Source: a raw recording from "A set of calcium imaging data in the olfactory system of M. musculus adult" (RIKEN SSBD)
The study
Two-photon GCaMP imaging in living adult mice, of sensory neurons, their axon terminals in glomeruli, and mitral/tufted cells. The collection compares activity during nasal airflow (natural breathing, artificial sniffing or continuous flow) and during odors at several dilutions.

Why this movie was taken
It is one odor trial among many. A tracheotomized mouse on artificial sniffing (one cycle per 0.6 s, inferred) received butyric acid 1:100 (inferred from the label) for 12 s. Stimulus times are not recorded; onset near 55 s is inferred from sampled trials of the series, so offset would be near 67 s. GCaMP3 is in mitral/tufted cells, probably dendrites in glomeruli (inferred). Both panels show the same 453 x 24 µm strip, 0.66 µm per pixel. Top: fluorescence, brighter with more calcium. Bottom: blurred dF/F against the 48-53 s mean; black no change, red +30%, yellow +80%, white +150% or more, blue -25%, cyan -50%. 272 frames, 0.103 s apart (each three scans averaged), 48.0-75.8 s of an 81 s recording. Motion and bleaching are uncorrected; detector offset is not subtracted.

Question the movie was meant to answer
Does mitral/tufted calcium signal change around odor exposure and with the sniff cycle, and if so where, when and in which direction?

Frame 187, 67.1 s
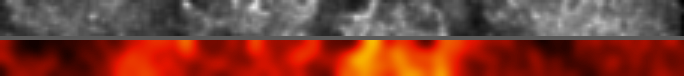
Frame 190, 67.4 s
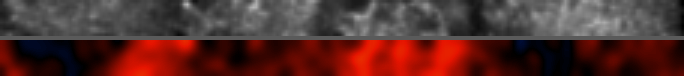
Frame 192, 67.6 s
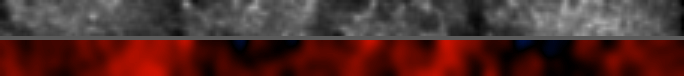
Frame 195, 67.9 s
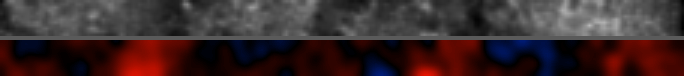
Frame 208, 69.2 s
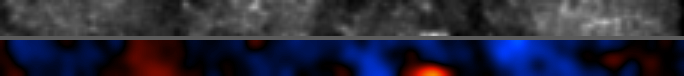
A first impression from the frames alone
One compact structure switches on just as its glomerulus switches off: a possible odor-offset response. Frames: at 67.8 s this spot is barely above its surroundings. By 67.9 s it is clearly raised, by 68.6-70.2 s it is about +50% or more and very bright in raw fluorescence, and it fades by about 71.6 s. The surrounding third territory falls to or below baseline over the same time. It does not follow the sniffs. The same border zone was also among the strongest and least sniff-modulated parts of the territory at the 61.4 s trough, so a tonically active element may sit there. Inference: a rebound or offset-excited cell or dendrite, perhaps released from inhibition when odor drive ends, possibly a cell type other than the tufts around it. Only its edge is in the strip, so its identity is open.

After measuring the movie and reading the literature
Glomerulus element fires again when odor ends
In all four repeats of one smell in one mouse, a small structure at the edge of a responding glomerulus brightened for about three seconds just after the smell ended, while the tissue around it went quiet.

Not tested, and not testable here: whether the response moves with odor duration (12.0 s in every trial), whether a blank valve switch evokes it, what cell it is, and whether inhibition is involved.

What is seen is solid. In the main movie a compact structure at the edge of the third territory is dim before odor, reaches about three times its resting brightness at 68.3-70.8 s (+197%), and is near rest again by about 72.5 s, while its territory sits 13% below baseline. It repeats in 4 of 4 trials of one strip in one mouse: +166%, +44%, +197%, +246%. Without any background fitting, the raw trace dips and rises again after offset in all four, with half-rise 0.44, 1.22, 0.73 and 0.55 s after the territory's half-fall. The four post-odor traces correlate at mean r 0.90, higher than all 5000 time-shifted controls. In two trials the structure lies inside the strip as a thin arc about 20-24 µm long. In-plane motion is at most 0.5 µm. Averaging, blur and cropping cannot create a three-second local event, though cropping hides its shape.

Several measurements narrow the claim. In movie 8 the event is weak and a blind strip-wide search misses it, so blind detection is 3 of 4. Strip position explains the weakest and strongest trials but not the order of the other two. Weak sniff locking remains in 2 of 4 trials. An extra excitation during odor, which I first saw in all four, survives every choice of background in only two. The structure is not tonically active. It is not unique: a second spot in territory 2 rises after offset in 3 of 4 trials. Later dimming of all territories shows uncorrected bleaching or drift.

The best reading is an odor-offset response of one element, probably a mitral or tufted process or cell. Its trigger, ownership by this glomerulus and mechanism are inferred; rebound from inhibition has no direct support, since the spot was never seen suppressed.

Offset responses are known. The nearest paper, PMC3578271, shows juxtaglomerular OFF cells (3% of responders) and proves offset locking with different durations. PMC4219419 reports occasional off-responses in mitral cells and none in almost 1000 external-tufted pairs. What is left as new is one repeatable example beside tissue that falls below baseline; it matters only if the element proves to be tufted. The source paper could not be found. Next: vary odor duration, add a blank valve switch, and move the strip 10 µm toward the structure.

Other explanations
1. Motion or depth change. Against: in-plane shift at most 0.5 µm per frame, pattern kept, event inside the strip in 2 of 4 trials, return to dim in 4 of 4. Depth was tested only through pattern. Probability 0.03.
2. Chance spontaneous event. Against: 4 of 4, null test 0 of 5000; no 4-SD event in about 28 s of pooled pre-odor time, which is short. One small later bump in movie 9 near 74.6 s. Probability 0.01.
3. Very delayed onset response, or one slow excitation seen through a falling background. For: in movies 7 and 10 the fitted excess is still 5-9 SDs at 64-67 s under two of the fits. Against: the raw trace dips and rises again in 4 of 4 trials without any fit. Probability 0.15.
4. Mechanical or airflow response to the valve. Not testable here. A valve also switches at onset; the first 2 s give excesses from -18 to +11 SDs depending on the fit, so this says nothing. Probability 0.1.
5. Glial calcium: slow, and known in juxtaglomerular astrocytes with longer stimuli (PMC3578271). Against: indicator described as M/T; rise up to +246%. Probability 0.1.
6. A cell or dendrite of another glomerulus: compatible with the best explanation; ownership by territory 3 is not shown.

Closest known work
Nearest: PMC3578271 (opened). Mouse juxtaglomerular OFF cells, 3% of responding cells, shown by varying odor duration; cells have weaker respiratory modulation than their glomerulus; 4 of 7 inhibited cells rebound. Same: calcium rise at offset in a small element by a glomerulus. Differs: synthetic dye in mixed cell types, 2 s pulses.
PMC4219419 (opened, passages): 15 s odor; mitral cells occasionally show off-responses, interneurons rarely, none in almost 1000 external-tufted cell-odor pairs; many responses peak late. Differs: cell bodies.
PMC8059884 (opened, passages): varied glutamate time courses on M/T dendrites, slow returns after offset; no offset rise in the passages read.
PMC3610170 (opened, passages): apparent offset responses can come from sniff bursts; here sniffing is artificial (inferred).
PMC5890244 (opened, keyword search): sister M/T cells differ in timing; no offset passage found. PMC6620393 (opened, passages): vasopressin tufted cells in rat slice, rebound spikes after hyperpolarisation in 9 of 23. PMC8275716 (opened): no match for offset words.
Left as new: one repeatable example in a GCaMP3 M/T recording, beside tissue going below baseline.

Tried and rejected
Motion, saturation, duplicate frames: rejected. Strip-edge artefact: rest of the bottom row has median dF/F -0.07 to +0.01; rejected. Processing: averaging three scans and light smoothing cannot make a 3 s event at one place; the color blur only spreads and weakens it; the 24 µm crop hides the structure's true shape and makes its size vary between trials.
Weakened on recheck: a separate earlier excitation during odor. I first saw it in 4 of 4 trials with one fit; it survives all fits in 2 of 4.
Rejected: uniqueness. A spot at columns 84-86 (territory 2) is found in movies 8, 9, 10 but not by either search in 7; a patch near column 51 is found at z>4 in 7, 9, 10 and rises after offset in 7 and 10. Rejected: tonic activity. Not upheld: full absence of sniff locking (2 of 4).

